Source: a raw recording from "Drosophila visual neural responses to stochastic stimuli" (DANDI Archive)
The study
The authors altered ion channel expression in single cell types of the fly's motion-detection circuit and asked how the timing of excitatory and inhibitory inputs relates to the speed tuning of motion detection. Mi1 neurons of the medulla excite T4, the direction-selective cells for moving light edges.

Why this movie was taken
It is one of many recordings of identified neurons, from manipulated and control flies, made during visual stimulation; it was not chosen for what it shows and may be uneventful. The optic lobe of a living female fly is imaged by two-photon microscopy (930 nm). Mi1 carries a dominant-negative Shaker potassium channel and GCaMP6f, which brightens as calcium rises. One grey fluorescence panel. The clip is a 59.69 s excerpt (raw frames 2529-3308 of 10105), with 4 raw frames averaged per frame, about 0.31 s apart, so faster changes are blurred. Times assume 13 Hz; the file's series header says 3 Hz, taken to be an error. Scale and the stimulus shown are not recorded. Frames appear already motion-corrected, which can leave black margins and jumps; bleaching is not corrected. Horizontal stripes or uniform flicker are probably stray stimulus light. Contrast is fixed within this movie only; the picture may be rotated or mirrored.

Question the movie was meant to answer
How does calcium in Mi1 neurons with this channel manipulation vary over time during visual stimulation?

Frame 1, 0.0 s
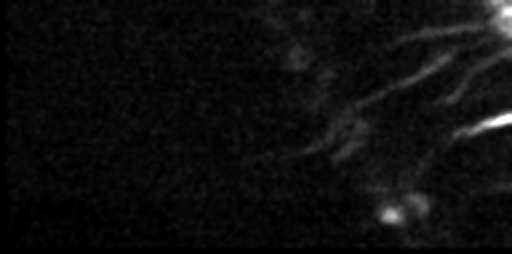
Mi1 neurons are columnar cells of the medulla, roughly one for each point in visual space. In other work, L1 inhibits Mi1 with glutamate; light silences L1, so Mi1 is released and depolarizes. Glutamate-gated and GABA-gated chloride channels together shape this ON response, and Mi1 keeps it when it alone loses the glutamate-gated channel (PMC6845231), so L1 is not its only route. Mi1's graded voltage opens calcium channels, and acetylcholine released in the deep medulla excites T4 dendrites. Shaker normally passes a fast, inactivating potassium current that opposes depolarization. Dominant-negative subunits join the channel tetramers and disable them, so Mi1 responses may become larger or slower, shifting the timing of T4's excitatory input. GCaMP6f will report the resulting calcium, though averaging hides fast kinetics.

At this moment several thin neurites, probably Mi1 axons or cell-body fibres, run roughly side by side toward a bright mass at the edge of the field, which could be an arbor or a cluster of somata. One neurite is far brighter than its neighbours, and two rounded structures, perhaps terminals or somata, lie beyond a faint, branched patch of probable arbor. A single frame cannot say whether the bright neurite holds more calcium, expresses more GCaMP6f or simply lies better in focus. The dimmer neurites still carry visible indicator, so they give a starting level against which later changes can be judged.

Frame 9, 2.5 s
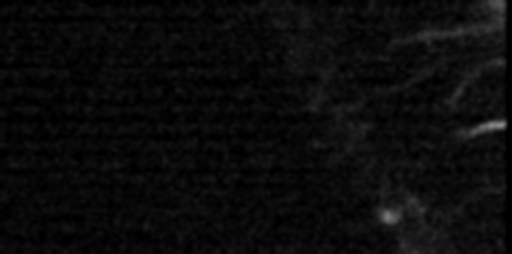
The Mi1 signal falls in most labelled structures late in this interval, just as striped stimulus light appears, but the fall cannot yet be read as a drop in calcium. Up to about 1.5 s the brightest and curved neurites keep roughly their starting level, while the uppermost and oblique neurites have already lost about a quarter and the edge mass fades after a brief gain. By 2.2 s the brightest neurite, the oblique cell's arbor and the rounded structures have all dimmed, and they remain dim at 2.5 s. The curved neurite gains for a moment before it too weakens.

A visual stimulus that returned L1's inhibition could lower calcium across many columns, and GCaMP6f could follow such a fall within this time. The stripes and the fall are both clear at 2.2 s, one frame before a blank margin shows that the tissue has shifted sideways, which suits a stimulus-linked change. However, the early loss of the edge mass suggests the brain was already moving, so the neurites may also be partly out of focus. Uneven loss fits that: the uppermost neurite remains visible while its neighbour nearly vanishes. Recovery without a return to the original position would favour calcium.

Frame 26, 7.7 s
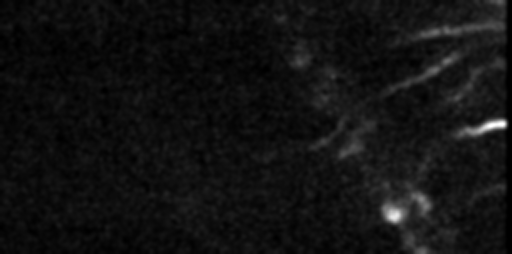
Mi1 signal returns, but each cell follows its own course, so there is no single recovery across the columns. The brightest neurite has recovered by 3.4 s, when the uppermost is near its faintest. The lower neurite and the arbor patch below the rounded structures rise together from about 5 to 6.5 s, and the curved neurite and rounded structures strengthen by 6.8 s. The oblique neurite is nearly lost until then and is clear only at 7.7 s, when the curved one has weakened again.

The stripes that arrived at 2.2 s end near 7.1 s, and the oblique neuron and its arbor gain within about half a second. It was dim for the whole striped bout, so its calcium may follow the stimulus, while the brightest, curved and lower cells rose during the same bout. Each Mi1 samples a different point in space, so one stimulus could raise calcium in one column and lower it in another.

Fine branches emerge near the arbor along with the oblique neurite, which would also fit a shift in focal depth. The signal is strong at 7.7 s with a margin like that at 2.5 s, so sideways position does not set brightness.

A faint process extends from the brightest neurite toward the rounded structures, which may be its terminals.

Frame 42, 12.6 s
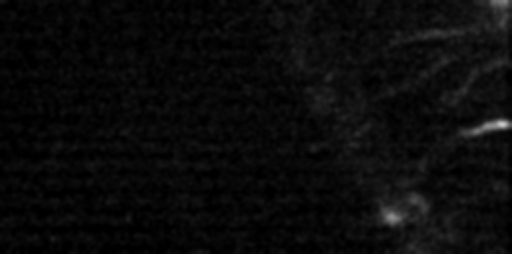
Individual Mi1 neurons become traceable through their arbors, before signal falls again across the field. By 8.3-8.6 s the oblique neurite runs through the branched patch and continues beyond it; by 10.2 s the brightest neurite connects clearly to the rounded structures. These structures line up with the other faint patches, so they are probably arbor swellings in one medulla layer. In other work Mi1 arborizes at several depths along one axon, so my earlier suggestion that they are terminals is less secure.

The oblique neuron, its arbor and the process beyond decline together and are faint by 11.4-11.7 s, before stripes return at about 12.0-12.3 s. Its calcium may therefore adapt or decay while the unstriped stimulus is still on. The brightest neurite stays strong into the first striped frame, at 12.3 s, then loses nearly half its signal by 12.6 s. The edge mass, which had surged into view from 10.2 s, drops by half in the same step, so movement probably explains much of that abrupt loss, although a stimulus-linked calcium fall may contribute.

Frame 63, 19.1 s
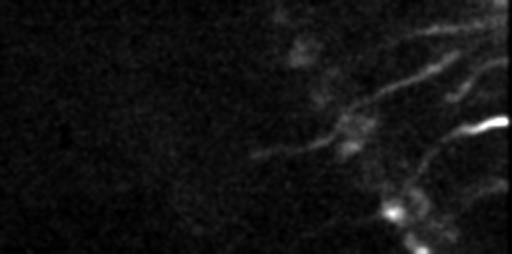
Most Mi1 signal stays low until about 16 s, then returns neuron by neuron. The curved neurite is the exception, strong from 13.2 to 15.4 s. The brightest neurite and its rounded arbor swelling reach their lowest level near 14.8 s. The uppermost neurite strengthens by 16.0-16.9 s, the oblique neurite reappears through its arbor from 17.2 to 17.8 s, and the brightest neurite gains from 18.5 s and peaks at 19.1 s, together with its connecting process and swelling. The lower neurite, clearest at 17.8 s, is fading by then.

The joint rise along one cell fits depolarization opening calcium channels, and the staggered order could reflect columns viewing different points in space. Fine processes also come and go at nearly constant sideways position, so slow depth drift could contribute.

Stripes lasted from about 12.0 to 17.2 s, a second bout of five seconds, and for the second time the oblique neuron recovers as they end, here with the margin unchanged. The stray light averages about the same with and without stripes, but flickers less from frame to frame during them. They therefore probably mark a steady screen alternating with a changing stimulus, rather than brighter light, and Mi1 calcium would rise when contrast starts to vary.

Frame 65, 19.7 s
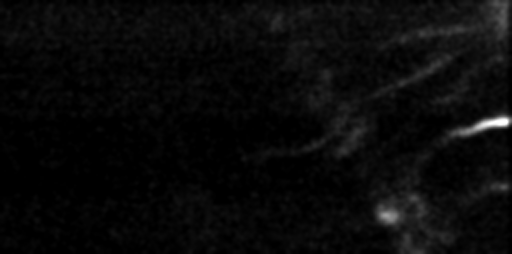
The coordinated rise along the brightest Mi1 neuron breaks up within about half a second. At 19.4 s its neurite, connecting process and arbor swelling are still linked, with the swelling only slightly dimmer. By 19.7 s the connecting process has almost gone and the swelling has weakened, while the neurite stays bright, although display saturation could hide a modest fall there. The oblique neurite, its arbor and the curved neurite also fade over this last step.

Calcium could be leaving the arbors as input falls, through reduced channel opening, pumping and buffering; GCaMP6f can show a partial fall this quickly. Thin arbor branches might also clear calcium faster than the thicker neurite. But the oblique cell's arbor changes outline as well as brightness, and the tissue shifts slightly, so tilt or depth movement probably contributes. That weakens my use of the joint rise at 19.1 s as evidence for depolarization, since a focal shift could reveal the same connected parts together.

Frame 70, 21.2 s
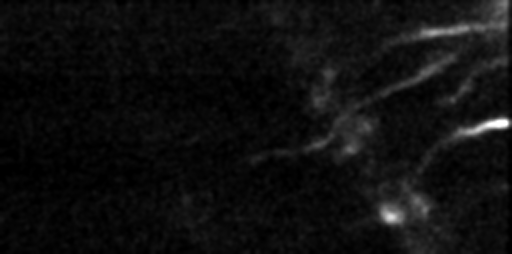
Several Mi1 neurons brighten together after a brief further dip, the most widely shared rise since the 16-19 s recovery. The oblique neurite and its arbor are weakest around 20.0-20.3 s; from 20.6 s they strengthen along with the uppermost neurite and the arbor swellings of the brightest cell, and at 21.2 s the oblique neurite can again be followed through its arbor. A brightness change spanning many columns could relieve several Mi1 cells of L1 inhibition at once, and a rise over about half a second suits graded calcium entry.

Depth movement remains a strong alternative. The lower neurite fades as the others gain. The brightest cell's connecting process reappears at 20.0 s while its swelling dims, nearly vanishes at 20.6 s, then returns. Such opposite changes within one cell weaken my 19.7 s suggestion that thin branches were clearing calcium faster; that loss was probably mostly a focal shift.

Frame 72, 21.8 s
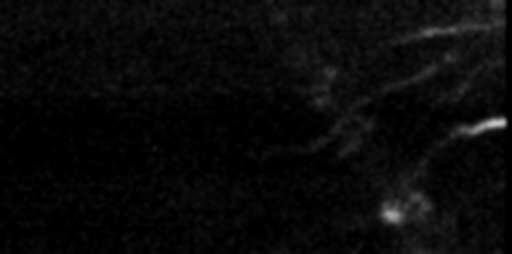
The Mi1 neurons lose signal together, reversing the shared rise of 20.6-21.2 s in about the same time. The uppermost, oblique and curved neurites dim in two steps, at 21.5 and 21.8 s. The brightest neurite, near display saturation at 21.2 s, is clearly dimmer by 21.8 s, and its arbor swelling weakens less than the oblique cell's arbor.

This fall is a better candidate for calcium than most earlier ones, because the cells keep much of their form: the oblique neurite can still be traced through its arbor, and the brightest cell's connecting process persists. Renewed L1 inhibition could close calcium channels across several columns, and GCaMP6f can dim this fast. Loss of stray light cannot explain it, since the uppermost neurite fades further at 21.8 s while the background around it brightens.

Even so, the oblique neurite's outer end breaks into a separate spot as the tissue shifts slightly, so focus probably still contributes. Without a control, Shaker loss cannot be linked to this timing.

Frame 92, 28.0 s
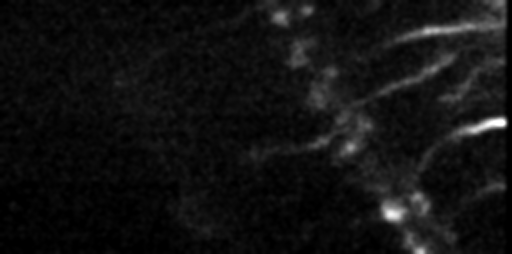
The Mi1 neurons flash together for a single frame at 22.5 s, follow separate courses for about five seconds, then brighten together in the last second. The flash, in the uppermost, oblique and curved neurites and the brightest cell's swelling, comes just as stripes return at 22.2 s; a brief calcium response to the stimulus change or a momentary movement could produce it. The curved neurite is then clear from 22.8 to 26.2 s while the oblique one declines almost to background by 27.1 s. The lower neurite emerges by 25.8 s with neighbouring arbor swellings. These opposing trends could mean columns seeing different contrast, or a slow tilt in depth.

Between 27.1 and 28.0 s the oblique neuron rebounds along its length, including its arbor and the process beyond, and the row of arbor patches brightens across columns. The blank margin does not change, and the lower and curved neurites gain slightly, so a shared calcium rise is more plausible here. Faint new patches beyond the row may be arbors in another medulla layer, revealed by either calcium or focus.

This third striped bout again lasts about five seconds and ends near 27.1 s, so the oblique neuron has now rebounded within a second of stripe offset three times. The brightest, uppermost and curved neurites were strong during this bout, so it does not suppress all Mi1 cells.

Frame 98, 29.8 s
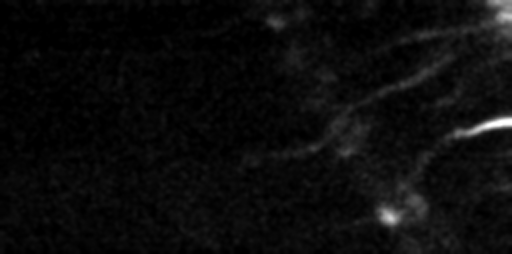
The shared Mi1 rise comes apart over nearly two seconds, with calcium probably falling in several columns while the focus also shifts. The uppermost neurite weakens first, from 28.3 s. The brightest cell runs the other way: its neurite, connecting process and swelling keep gaining to a peak at 28.9 s, and only then weaken. The lower neurite and its neighbouring arbor patches are largely lost by 29.2-29.5 s, while one patch farther along the row regains its peak at 28.9 s before the row fades by 29.8 s. The oblique neuron dims yet stays traceable through its arbor and beyond, which suits a graded calcium fall as inhibition returns. GCaMP6f usually decays faster than this, so the indicator alone would not explain such a gradual decline.

Other changes look mechanical. The curved neurite nearly disappears at 28.9 s, returns by 29.2-29.5 s and fades again, too erratic for simple calcium clearance. The edge mass strengthens as the blank margin closes, so movement brings more of it into view. Cells peaking almost a second apart could be columns with different input, or different depths passing through focus.

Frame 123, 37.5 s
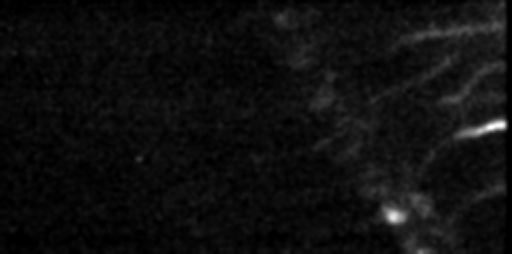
The Mi1 neurons pass through a deep dim phase and then brighten together, probably as calcium re-enters several columns. The brightest cell and the oblique one dip briefly at 31.4 s and recover, then the oblique neuron is almost lost by 32.3 s, as the curved one strengthens, a trade-off that could be focal tilt or different local contrast. The brightest neurite holds until about 33.2 s, then falls sharply by 35.1 s along with its swelling and connecting process. The curved neurite persists, so the loss is not uniform.

From 36.6 s the brightest, uppermost and lower neurites gain while the blank margin is still at its widest, which favours calcium. The oblique neuron and the arbor patches join at 37.5 s, but the margin has halved by then, so that last step may be partly refocusing. The oblique cell's process beyond its arbor stays mostly missing.

Stripes ran from about 32.3 to 37.2 s, the fourth five-second bout. The oblique neuron has strengthened within about a second of the end of each one, near 7.1, 17.2, 27.1 and 37.2 s. The ten-second rhythm therefore belongs to the stimulus light and is not random drift. The margin also narrows as stripes end, so fly movement locked to the stimulus could still produce part of the rise.

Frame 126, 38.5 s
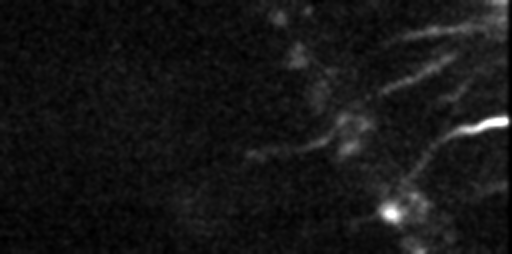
The oblique Mi1 neuron comes into view almost end to end, probably because its calcium rises after the stripes end while its axon also re-enters the focal plane. Its neurite strengthens gradually, and between 37.8 and 38.2 s its diffuse arbor resolves into a loop of branches around a darker core and the process beyond reappears. A second thin process emerges past the brightest cell's swelling, running the same way. Both are probably axons continuing toward another medulla layer, though the frames do not show whether it is the deep one where Mi1 contacts T4.

Calcium entry would brighten arbors but not sharpen their outline, and the curved neurite fades as these cells gain, so movement explains part of the change. The brightest cell's neurite, swelling and connecting process still gain together, which allows a real calcium rise there.

The blank margin closes completely by 37.8 s, so the rise at 37.5 s may have been the start of refocusing. The stripes show that the stimulus itself repeats about every ten seconds; what stays open is how much of each rise is calcium and how much is a repeated movement of the brain.

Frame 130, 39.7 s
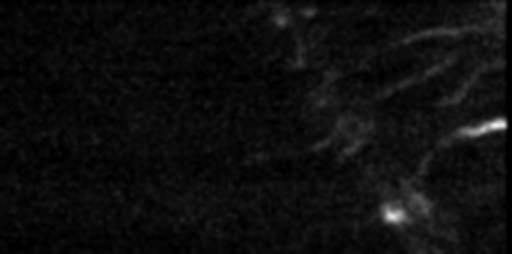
The Mi1 neurons that came into view together at 38.5 s now dim in sequence, probably because their processes are leaving the focal plane, perhaps while calcium also falls. The oblique axon is still continuous through its arbor at 39.1 s. Its signal then drops, and by 39.7 s the arbor is a faint ring and the process beyond is broken. The lower neurite and the thin process past the brightest cell's swelling are largely lost by 39.4 s. The brightest neurite weakens steadily from 38.5 s and by 39.7 s is entirely out of saturation, so this signal loss is not hidden by clipping.

Renewed L1 inhibition could reduce calcium entry across these columns, and GCaMP6f could follow on this timescale; no stripes return, so the steady screen is not the cause. However, the curved neurite becomes traceable over a longer stretch, two arbor patches farther along the row persist, and the connecting process changes course as it fades. The blank margin also reopens at 39.4-39.7 s. Uniform calcium loss explains none of these, whereas tilt or depth movement explains them together. This suggests that refocusing also contributed to the preceding rise.

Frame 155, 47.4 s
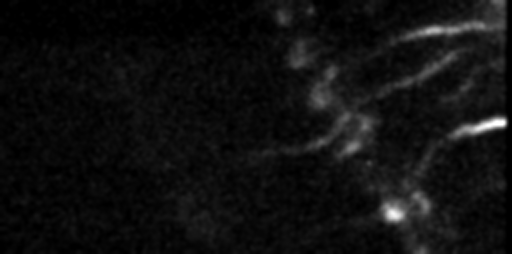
The Mi1 neurons first diverge, then several brighten together twice. From 40.9 to 43.7 s the oblique neuron and its arbor are almost lost, while the brightest cell's neurite, connecting process and swelling strengthen together to a peak at 41.8 s, and a thin process reappears beyond the swelling. That opposition suits columns seeing different contrast, or focal tilt.

Between 44.3 and 44.9 s the oblique neuron returns through its arbor and beyond without cost to the brightest cell, and the blank margin widens instead of closing. Earlier rises usually came as the margin closed, so this one is a stronger case for calcium. By 46.2 s its arbor and the brightest cell's swelling dim in place, while the uppermost neurite and its neighbouring patch keep gaining, and by 47.4 s the oblique arbor and the swelling recover along with patches across the row. Relief from inhibition reaching the columns at different times fits this, although a depth change is not excluded.

Stripes run from about 42.2 to 47.3 s, again five seconds, and the 47.4 s rise comes as they end. The 44.9 s rise began in the middle of the bout, so stripe offset is not the only thing that raises Mi1 signal.

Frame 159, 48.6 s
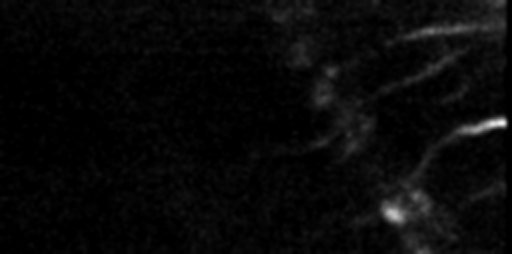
The Mi1 neurons lose the shared rise within about a second, but not in step, so a calcium fall is probably mixed with a focal shift. The first drop, at 47.7 s, is shared: the oblique cell's arbor loses about a third, and the uppermost neurite and the row of arbor patches about a quarter. The brightest cell does not take part; its swelling and connecting process hold or gain slightly until 48.0 s and dim only at 48.3-48.6 s. Renewed L1 inhibition reaching columns at different times could do this, and GCaMP6f can follow such a fall.

However, the brightest cell's connecting process stays continuous through 48.3 s as its swelling begins to fade, and the lower neurite emerges. At 48.0 s the oblique axon is again traceable through its still-dim arbor. Calcium loss in these columns would not reveal more of these processes; a small depth change would. The 47.4 s peak in the oblique arbor was therefore brief. It also fell while the stimulus remained unstriped, so the end of stripes starts the rise but does not keep calcium high.

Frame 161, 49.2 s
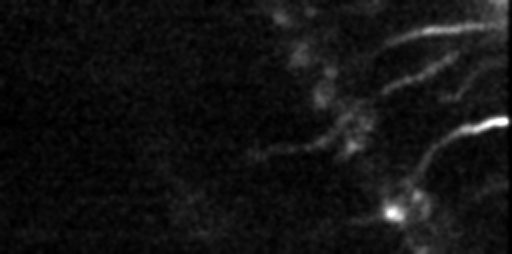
The Mi1 neurons regain signal across several columns within about 0.6 s, probably through renewed calcium entry combined with a small movement. The brightest cell gains along its neurite, connecting process and arbor swelling by 48.9 s, with little change in their layout, which fits depolarization spreading through one cell as L1 inhibition eases. The uppermost neurite, the oblique cell's arbor and its process beyond strengthen further by 49.2 s. A slight rise in background cannot account for these much larger local gains.

Movement still matters, because the blank margin closes over the same frames. The oblique neurite gains in its middle but loses its link to the arbor, while the curved neurite is exposed over a longer, bent course and the lower one does not gain. Calcium alone would not cut a neurite off from its own arbor.

This rebound comes only two seconds after the 47.4 s peak and with no change in the stripes. The stray light fluctuates within these unstriped periods, so the stimulus itself may vary on this shorter scale and drive Mi1 repeatedly between the slower, ten-second steps.

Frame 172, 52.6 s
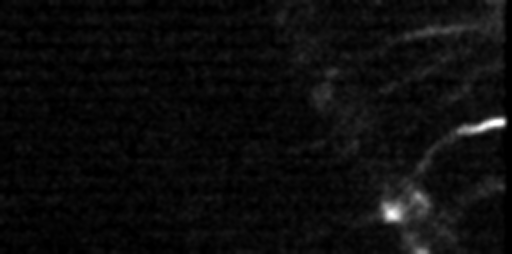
The Mi1 neurons peak together once more at 49.5 s and then separate, with the oblique cell losing signal over about three seconds in an uneven decline. The uppermost neurite reaches its strongest level at 49.5 s. The oblique cell falls by 49.8 s, rebounds at 50.8 s along with the uppermost and curved neurites and the brightest cell's swelling, and falls again; its arbor is a few faint strands by 51.7-52.0 s while its neurite fades more slowly. Repeated, partial relief from inhibition could produce such steps, and GCaMP6f is fast enough to follow them.

The brightest cell's swelling and connecting process dip twice, at 50.5 and 51.1 s, with the 50.8 s rebound between, and recover by 52.0 s. At the second dip the swelling blurs as the edge mass appears, and its two lobes sharpen as the margin returns, so movement explains much of that one.

Between 52.0 and 52.6 s the uppermost, oblique and curved neurites drop together, but the brightest cell barely changes, ruling out uniform signal loss. Stripes return with this drop, in step with the earlier five-second bouts. Some columns may therefore lose calcium when the changing stimulus stops, although the oblique arbor's decline began well before it.

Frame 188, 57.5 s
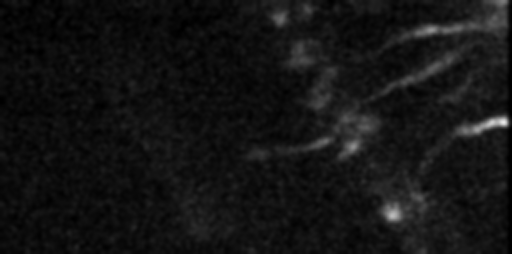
The Mi1 neurons trade places and then brighten together, probably as calcium enters several columns while the brain also moves. From 52.6 to 55.1 s the brightest cell holds its signal while the oblique one is almost lost; the curved neurite sharpens, and the lower one peaks at 53.5-54.2 s. By 56.0 s the oblique neurite is returning just as the brightest cell's neurite and swelling dim, reaching their minimum at 56.6 s. Such opposition suits tilt or unequal local contrast.

Between 56.6 and 57.5 s that trade-off ends. The brightest cell partly recovers while the oblique arbor, its process beyond, the uppermost neurite and the row of arbor patches gain strongly. Relief from L1 inhibition fits, although the lower neurite and the patch below the swelling stay missing, and the blank margin closes over the same second, so part of the gain may be refocusing.

The sixth striped bout ends near 57.2 s, and a shared strengthening again falls at its end, as near 7.1, 17.2, 27.1, 37.2 and 47.3 s. The stray light therefore establishes a ten-second stimulus cycle. But the oblique cell and the row began to rise at 56.0 s, while stripes were still on, and the margin has narrowed at every stripe offset, so movement locked to the stimulus probably adds to the calcium signal.

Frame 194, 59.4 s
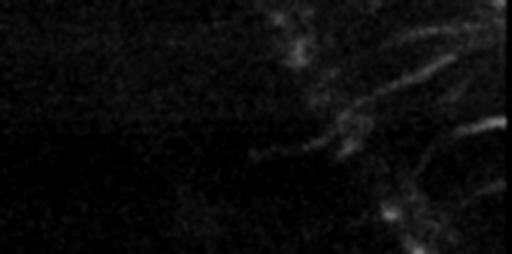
The Mi1 neurons reach the peak of their shared rise at 57.8 s and then lose signal together, probably as calcium enters several columns and falls again while the brain moves. At the peak the brightest neurite briefly saturates, its swelling brightens without saturating, and the oblique neuron is continuous through its arbor and beyond. The uppermost and curved neurites also gain, so the trade-off seen at many earlier rises is absent, which suits a shared calcium rise. However, the blank margin is closed from 57.5 to 58.2 s and reopens at 58.5 s, exactly when the signal falls, so a brief movement through better focus could produce the same rise and fall.

The fall by 58.5 s spans all these cells, quick enough to fit GCaMP6f after L1 inhibition returns. The oblique neuron rebounds strongly at 58.8 s while the brightest cell recovers only slightly, then both fade. A similar dip and rebound followed the 47.4 s peak, so this may be part of the stimulus response, or repeated movement.

By 59.4 s the lower neurite and the patch below the swelling have emerged while the others dim. That suits a depth shift or unequal column input, so the decay cannot be read as calcium clearance alone, or attributed to Shaker loss without a control.

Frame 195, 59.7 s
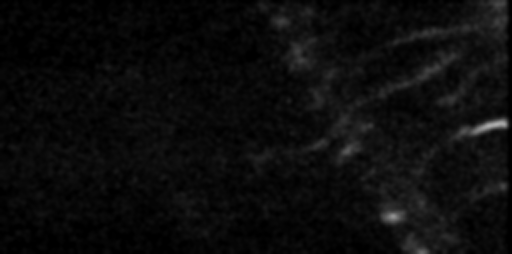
The Mi1 neurons diverge in this last step, so the fall since 57.8 s does not continue as a shared loss of calcium. The brightest neurite regains signal, and its swelling brightens slightly, while the oblique neuron dims along its neurite, arbor and the process beyond. A bent neurite between them, probably the curved one, becomes easier to trace, and the uppermost barely changes.

Calcium could be rising in one column while inhibition lowers it in another. The oblique cell changes as a unit, as it has through the minute, which suits a change in that neuron's calcium. In the brightest cell the connecting process does not follow its neurite and the swelling flattens, so a small tilt or depth shift probably contributes there.

Over the minute, each cell's neurite and arbor rise and fall together far more closely than neighbouring cells do, and the oblique cell and the row are brighter in unstriped than in striped periods. These are the best evidence for calcium driven by local input and by the stimulus cycle. Movement locked to that cycle confounds their size and decay, and without matched control flies their timing cannot be tied to Shaker loss.

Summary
Mi1 neurons carry ON signals to T4. In other work, light silences L1 and lifts its glutamatergic inhibition, with GABA-gated channels also shaping the response (PMC6845231); Mi1 then depolarizes, calcium enters, and it releases acetylcholine onto T4. Disabling Shaker should weaken a fast potassium brake on that depolarization.

Here several Mi1 neurites run toward a row of arbors, probably in one medulla layer. Stray light shows the stimulus alternating about every five seconds between a striped, steady state and an unstriped, fluctuating one, a ten-second cycle. The oblique neuron and part of the arbor row follow it: they are roughly twice as bright in unstriped periods and usually rise within a second of stripes ending, near 7, 17, 27, 37 and 57 s. The brightest, curved and lower cells follow it weakly or not at all. Within each traceable cell, neurite and arbor change together while neighbours diverge: from 52.6 to 55.1 s the brightest cell holds its signal while the oblique cell almost vanishes. No lasting loss of indicator is evident; the brightest cell is brighter in the last third than in the first.

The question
The movie answers partly. Mi1 signal fluctuates throughout the minute, with a stimulus-locked part in some cells and independent courses in others. The best cases for calcium are 17.2-17.8 and 27.1-28.0 s, when the oblique neuron rises as stripes end with the margin not closing, and 44.3-45.2 s, when it rises while the tissue shifts the other way, though stripes are still on. The largest late shared rise, at 57.8 s, is less secure because the brain moves in and out over the same second. The brain shifts sideways after every stripe offset, so movement locked to the stimulus must contribute; sideways position alone does not account for the oblique cell's cycle, but depth is not measured. Saturation, movement and averaging prevent reliable amplitudes or kinetics. A second recording from this fly shows the same cycle more strongly, but the control recordings do not show a matching stimulus, so nothing here shows what losing Shaker changed.

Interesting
First, the cycle raises signal when stray light fluctuates, although its average level is nearly unchanged. Mi1 may respond to changing contrast and rectify it into calcium, so that a steady screen leaves it low. Confidence is moderate; the stimulus record would settle what the two states are. Some rises, at 44.6 and 56.0 s, begin before the stripes end, which this idea does not explain.

Second, the oblique and brightest cells often follow opposite courses, as at 52.6-55.1 s and 56.0 s. Neighbouring columns may see different contrast, or the tissue may tilt. Because a cell's neurite, arbor and onward process change as a unit, I favour separate column inputs, with moderate confidence, with tilt adding at times such as 39.7 s. Mapping each cell's receptive field while imaging several depths would separate these.

Third, one Mi1 neurite stays far brighter than the others for most of the minute and swings slowly, largely outside the stimulus cycle. That cell could express more GCaMP6f, hold more resting calcium or lie better in focus. The cause is uncertain; a co-expressed calcium-insensitive red marker and lifetime imaging with a suitable calcium sensor could tell, and comparison with control Mi1 under the same stimulus would test any Shaker effect.

